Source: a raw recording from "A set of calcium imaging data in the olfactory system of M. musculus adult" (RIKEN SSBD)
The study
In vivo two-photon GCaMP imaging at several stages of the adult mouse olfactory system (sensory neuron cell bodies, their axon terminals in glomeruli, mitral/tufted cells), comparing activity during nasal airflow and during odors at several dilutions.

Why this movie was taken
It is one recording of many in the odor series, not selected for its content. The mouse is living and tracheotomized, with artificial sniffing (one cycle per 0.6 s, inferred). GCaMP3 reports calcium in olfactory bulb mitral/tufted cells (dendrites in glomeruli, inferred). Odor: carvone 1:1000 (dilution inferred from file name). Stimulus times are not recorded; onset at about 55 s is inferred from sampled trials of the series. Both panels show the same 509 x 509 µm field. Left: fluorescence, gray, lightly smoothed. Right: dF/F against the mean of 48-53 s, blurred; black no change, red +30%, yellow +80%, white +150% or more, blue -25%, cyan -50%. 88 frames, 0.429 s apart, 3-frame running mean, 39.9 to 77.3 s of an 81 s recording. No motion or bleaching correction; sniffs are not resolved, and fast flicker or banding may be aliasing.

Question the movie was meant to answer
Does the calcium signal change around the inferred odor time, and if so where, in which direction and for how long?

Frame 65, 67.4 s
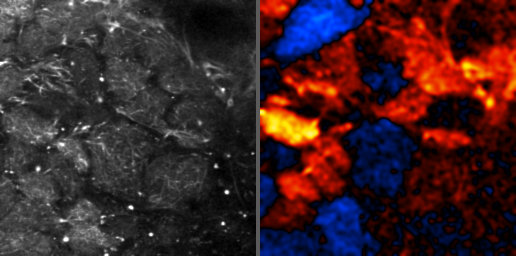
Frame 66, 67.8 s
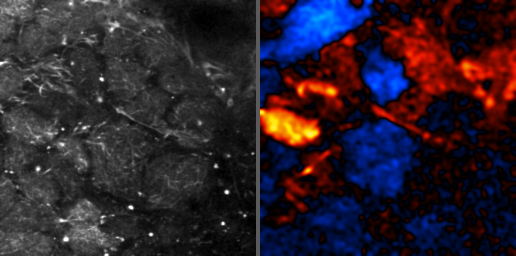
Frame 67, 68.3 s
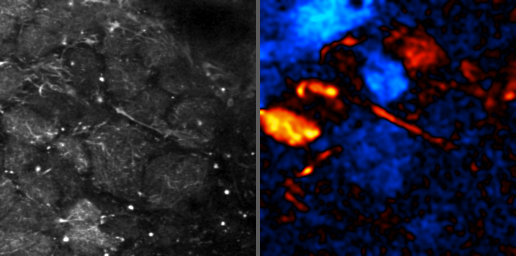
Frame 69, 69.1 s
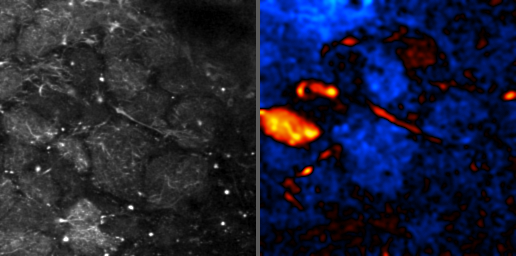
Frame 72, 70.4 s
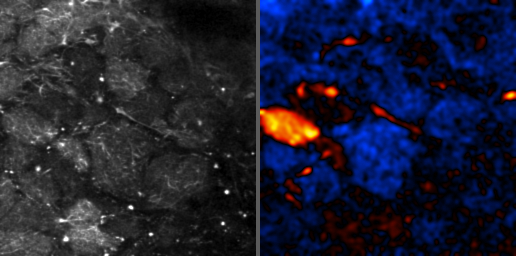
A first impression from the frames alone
Odor offset triggers a new, deep calcium loss confined to glomeruli with opposite odor responses. Frames: as excitation collapses, the upper-left glomerulus goes from moderate suppression to about -40%, and the upper-central one crosses from weakly raised to about -27%. Both losses stop at glomerular borders and lift over a few seconds. If suppression only mirrored odor-driven inhibition, the upper-left glomerulus should recover at offset, as the lowest one does. Inference: offset may add a distinct event, such as inhibition outlasting its opposing excitation, a sensory-neuron undershoot that removes airflow-driven tonic input, or afterhyperpolarization. The last alone fits poorly for a glomerulus that was not excited. The size of the loss also implies substantial tonic calcium before odor. The notes report the same pattern in two repeat trials.

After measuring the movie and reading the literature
Some odor-processing clusters dim briefly when odor stops
When the smell is inferred to end, calcium in two zones of a mouse olfactory bulb (3 of 19 sampled boxes) falls about 30-40% below rest for about two seconds in all three trials examined, while three of four boxes that the odor had suppressed return to rest with little or no dip; the cause was not tested.

The cause of this dip cannot be tested with the movies available: there is no clean-air switch, no image of the sensory axons, no drug and no second odor duration. What can be counted is the event. In 3 of 19 sampled boxes, in 3 of 3 trials, calcium falls more than 20% below its later resting level just after the inferred odor end. Two of the boxes touch, so this is two or three glomeruli.

The upper-left suppressed core goes from about -17% to -36%, and the upper-central glomerulus from about +12% to -34%; both recover by 73-77 s. The lowest suppressed glomerulus shows the opposite: it returns from about -26% to rest within the same second. Lower-left does not dip either, and left-edge is marginal. So only 1 of 4 suppressed boxes deepens at offset. The reader's 'confined to glomeruli with opposite responses' is too strong: most of the remaining boxes do not dip, the deepest loss lies beside the suppressed core, and the centre, right-middle and corner undershoot more slowly.

A sum of one excited and one suppressed trace does not reproduce the dip, so a slower component outlasting the odor is supported in these boxes. Overlap of excitation with slow inhibition is my preferred cause, at about 50%. It fits upper-central and the area beside the core, which rise and then sag. It fits the core less well, because that hardly rises, and it does not explain why most excited boxes lack a dip.

Sensory-neuron undershoot remains open. Dips are deeper in brighter boxes (Spearman -0.54), as loss of tonic drive would predict, yet the bright lowest glomerulus is spared. Afterhyperpolarization alone is disfavoured, since more excited boxes dip less. A stop in airflow is disfavoured because the sniff beat continues in the lowest glomerulus with similar amplitude and phase; in the dipping boxes that test is uninformative. Stray light may contribute to the upper-left core, whose absolute loss is close to its surround, but not readily to upper-central, which loses more than twice its ring.

The running mean blurs the dip and the unknown display offset shifts its size by several percent, but neither changes its sign. Movement and clipping are excluded.

The nearest paper opened, PMC8474650, reports suppressed and off-type output glomeruli in mouse. What remains is this exact form, a direct dip below rest at offset beside a prompt recovery. The likely source paper was not opened. I score it as a clean, repeatable, ordinary-to-moderate case from one field and one odor.

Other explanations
1. Undershoot or adaptation of sensory neurons, removing tonic drive (about 25%). For: PMC8059884 reports suppressed output nearly always with suppressed glutamate. Also, across 19 boxes, dips are deeper in brighter boxes (Spearman -0.54, p 0.018, uncorrected, boxes not independent), compatible with loss of tonic activity. Against: the equally bright lowest glomerulus does not dip. Not testable here.
2. Afterhyperpolarization of output cells alone (about 10%). Against: boxes more excited early dip less (Spearman +0.51), though residual decay in excited boxes confounds this; the upper-left core was not excited. It could still serve upper-central.
3. Airflow stopping at the valve switch (about 2%; a small change about 5%). Against: the 0.66 Hz beat expected from 0.6 s sniffs persists in the lowest glomerulus at 69-72.6 s, amplitude 0.026/0.029/0.023 versus 0.028/0.029/0.029 before, with phase within 16-27 degrees; lower-left keeps 0.021/0.021/0.015 versus 0.024/0.022/0.023 with phase shifts of 23-43 degrees. Weak point: only 9 frames, and an off-frequency fit there reaches 0.004-0.016. In the dipping boxes this test fails, because off-frequency amplitude (0.013-0.042) is similar to the beat.
4. Stray light from excited neighbours masking a deeper suppression (about 10-15% as main cause of the upper-left extra drop; overlaps 1 and the main explanation). For: core step 0.062-0.068 versus ring median 0.054-0.059 and dim ring 0.032-0.041. Against: upper-central loses 0.095-0.106 versus ring median 0.041-0.044 and dim ring 0.033-0.036. It still requires suppression outlasting odor.
5. Movement, clipping, repeated frames: shift <=0.3 px, darkest dip pixels 20-26 of 255, no duplicates. Bleaching: signal recovers by 73-77 s.

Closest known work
Nearest opened: PMC8474650 (passages). Same: two-photon output glomeruli in mouse, 62 of 500 measurements with complex dynamics not seen in input, including 28 on-and-off, 2 off, 2 off increase followed by suppression, 9 suppressed by odor. Left as new: a direct below-rest dip at offset, in 3 of 19 boxes, beside a suppressed glomerulus that simply recovers; passages read do not describe that. Extended-data traces were not seen.
PMC8059884 (opened, passages): suppressed output calcium with suppressed glutamate; no offset dip in passages read.
PMC4219419 (opened, passages): occasional mitral off responses, none in almost 1000 tufted pairs; sign not stated.
PMC3578271 (opened, passages): juxtaglomerular OFF responses are increases; INHIBITED responses also found.
PMC4919110 (opened, passages): prolonged odor hyperpolarization in M71 mice, transient in controls; electrical recording.
PMC6597857 (opened, passages): inhalation-linked suppression under artificial inhalation, not offset.
PMC7335155 (opened, passages): sensory-neuron antagonism; inhibitory responses in glomeruli.
PMC5719977, PMC3610170, PMC8275716, PMC5517565, PMC12236928 (opened, passages): no such dip in passages read.

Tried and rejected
Could processing produce it? The 3-frame running mean (about 1.3 s) blurs timing and makes the dip shallower, but cannot create a fall below rest seen in both raw directions of the step. Display offset: assuming -0.03 to +0.025 of full scale changes the dip from -29 to -37% (upper-central) and -35 to -42% (upper-left), so sign and control are stable. Baseline choice: the dip also exists against 73-77 s. The excerpt covers 39.9-77.3 s of 81 s, without gaps around offset. A single optical plane and stray light remain possible contributors for the upper-left core. Thin processes that look newly red at offset: boxes around two were already raised during odor and mostly decay slowly, though the step map shows a small local rise; not used as evidence. Movement, clipping and repeated frames rejected.

